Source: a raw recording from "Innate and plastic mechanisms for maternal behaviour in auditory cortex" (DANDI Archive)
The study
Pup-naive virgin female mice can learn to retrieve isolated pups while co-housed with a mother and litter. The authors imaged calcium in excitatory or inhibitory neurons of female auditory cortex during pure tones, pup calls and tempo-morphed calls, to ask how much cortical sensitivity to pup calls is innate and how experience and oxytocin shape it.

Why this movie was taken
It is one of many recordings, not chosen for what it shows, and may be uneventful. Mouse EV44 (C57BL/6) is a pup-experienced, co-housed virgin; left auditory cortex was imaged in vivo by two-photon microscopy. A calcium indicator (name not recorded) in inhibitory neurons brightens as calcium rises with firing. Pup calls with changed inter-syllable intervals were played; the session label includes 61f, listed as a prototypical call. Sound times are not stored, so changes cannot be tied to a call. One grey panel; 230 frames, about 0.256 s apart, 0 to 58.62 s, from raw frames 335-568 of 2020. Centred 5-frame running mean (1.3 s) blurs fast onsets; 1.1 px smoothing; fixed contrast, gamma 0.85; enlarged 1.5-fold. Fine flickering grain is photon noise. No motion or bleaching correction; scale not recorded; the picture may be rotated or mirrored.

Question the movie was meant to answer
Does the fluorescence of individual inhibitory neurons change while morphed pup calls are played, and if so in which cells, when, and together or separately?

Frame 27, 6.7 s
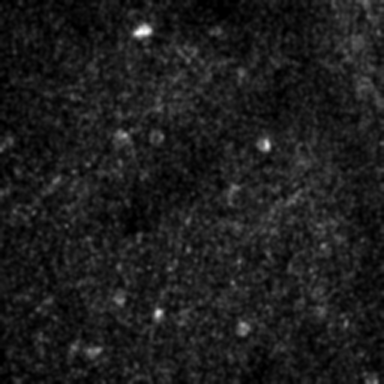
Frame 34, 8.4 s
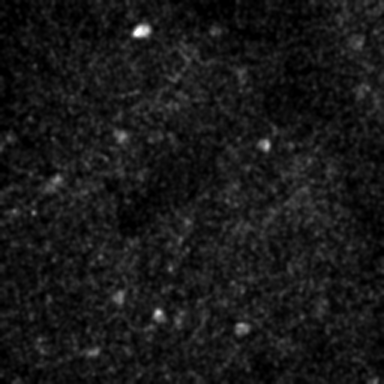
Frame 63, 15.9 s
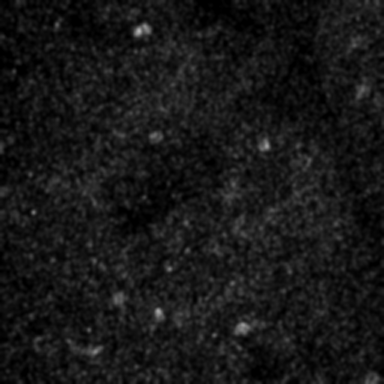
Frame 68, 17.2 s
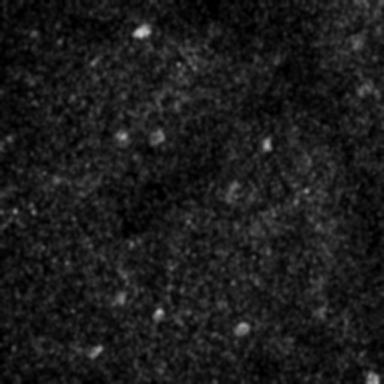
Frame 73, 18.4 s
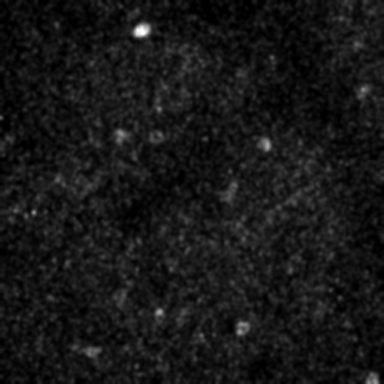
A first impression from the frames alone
Inhibitory neuropil answers every 10.2 s beat while each soma answers only on some. Seen: the haze brightens for 1-2 s at about 6.7, 16.9, 27.1, 37.4, 47.6 and 57.9 s, in the same two regions each time. Different somata join each time, and at the fourth wave the uppermost cell is near a trough. Known: the haze pools many out-of-focus dendrites and axons of labelled inhibitory cells. Inferred: the processes may carry a dependable call-locked signal while somatic firing varies with state or with the morph played. Slow vasomotion near 0.1 Hz is a rival because its period is similar, but brief events with even spacing fit it poorly.

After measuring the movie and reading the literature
Background haze pulses at exactly every 40th frame
In one mouse's hearing cortex, the blurred glow around labelled inhibitory cells brightened on six of six evenly spaced beats, probably once per sound trial, but when compared at equal size and place the glow was not clearly steadier than the cell bodies.

No sound log, silent control or morph order is available, so a call-evoked cause is untested; what follows on cause is inference.

Seen: blurred fluorescence from inhibitory processes and out-of-plane cells brightens on 6 of 6 beats spaced exactly 40 raw frames apart. Corner haze rises 17-29% and haze right of the dark patch 11-23%, against an off-beat maximum of 9.4%. The left-bottom haze stays within its off-beat range, and at beat four the whole-field rise is only 3.7%, so the wave is regional. The uppermost cell is low at beat four (-42%).

The timing suggests a trial clock. Peaks fall 3-6 frames after multiples of 40 from file start here and on 6 of 6 beats in rec_15980600, from the same mouse. In rec_15980594 only 3 of 6 beats are clean; motion-linked bouts dominate and that movie alone would not show the period. Three other mice show nothing at this phase (0 of 3). Recording lengths equal 20 plus whole 40-frame trials, so one sound per 40 frames is likely. Vasomotion would not keep file phase, and lateral shift explains under 0.3%. Trial-locked arousal remains possible.

The idea that processes are dependable while somata are not fares worse. Two of 22 detected objects rise on 6 of 6 beats even after ring subtraction. At equal area, single somata and haze patches are similar across the field (d' 0.50 v 0.67), and on the responding right side somata score higher (1.42 v 1.07). Against my reading, ring subtraction cuts those somata to 0.61, averaging fifteen patches gives 1.81 against 0.76 for somata, and patches beat right-side somata in rec_15980594. Shared signal in the haze plus spontaneous activity in bright somata accounts for most of this; a modest process-specific component is not excluded.

Processing: the 5-frame mean and smoothing blur onset, can make a rise appear up to two frames early, and make haze look smoother, but cannot create a 40-frame period. The 59-s excerpt limits the count to six of about 50 trials, and averaging a large region is itself what makes the haze look so reliable.

Nearest known work is PMC5519560, where neuropil in mouse visual cortex is more reliable than somata and pooling is said to make that largely expected. What remains new is a description in inhibitory-labelled auditory cortex of one mouse. The source paper could not be opened, so whether it plots this is unknown. The useful gain is practical: the haze may let trials be aligned though sound times were not stored.

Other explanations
1. Vasomotion. For: near 0.1 Hz. Against: 40-frame period at the same file phase in two recordings (6 of 6 each); dark-patch area unrelated in main (r=-0.02), although r=0.60 in rec_15980594 where motion confounds it. About 3%.
2. Lateral motion. For: -0.2 px y shift at beats (4th largest of 40 phases). Against: synthetic shifts <=0.24%. About 1%.
3. Trial-locked axial movement, startle or arousal. For: motion bouts in rec_15980594; template similarity falls at beat four in main. Against: template changes at beats are small in rec_15980600 (-0.029 to +0.017) where haze rises 23-53%, and mixed in sign in main. Axial motion as cause about 4%; arousal or movement-related neural activity rather than sound about 8%.
4. Light leak or electronic artefact. For: exact period. Against: in one frame set, tile changes run from -0.1 to 40 raw units. About 4%.
5. Processes carry a dependable call signal that somata lack. For: 15-patch averages better. Against: region-matched single ROIs and rec_15980600. About 8%.

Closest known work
Nearest: PMC5519560 (opened, passages). Mouse V1 two-photon: neuropil patches are more reliable than adjacent somata, even patches smaller than a soma; the authors call this largely expected from pooling. Same: dependable neuropil. Differs: vision, OGB/GCaMP neuropil, putative excitatory cells. Left as new: only that the haze of an inhibitory-labelled auditory field shows trial-period waves in one mouse; our equal-size comparison does not clearly reproduce its soma-patch difference.
PMC6338468 (opened, passages): neuropil of one labelled interneuron class (striatal cholinergic) as a pooled signal. Differs: striatum, spontaneous, microendoscope.
PMC8387235 (opened, passages): pup-call photometry and units in left auditory cortex of co-housed virgins; no inhibitory imaging in passages read.
PMC13321355 (opened, passages): brain-wide c-Fos to pup calls.
PMC10345144 (not opened): sound-evoked PV, VIP, SOM activity in auditory cortex.

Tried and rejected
Dark-patch area as vasomotion trace (no relation in main, confounded in rec_15980594). Synthetic lateral shifts (too small). Template similarity as an axial-motion proxy (no consistent beat change in main or rec_15980600; r=-0.82 with haze in rec_15980594, so its bouts are unsafe). 'Above 2 SD' single-ROI scoring (0.11 v 0.14, uninformative in main; does detect a soma in rec_15980600 at 0.83). Period folding in three other mice (no lock). Call times and morph order could not be recovered.

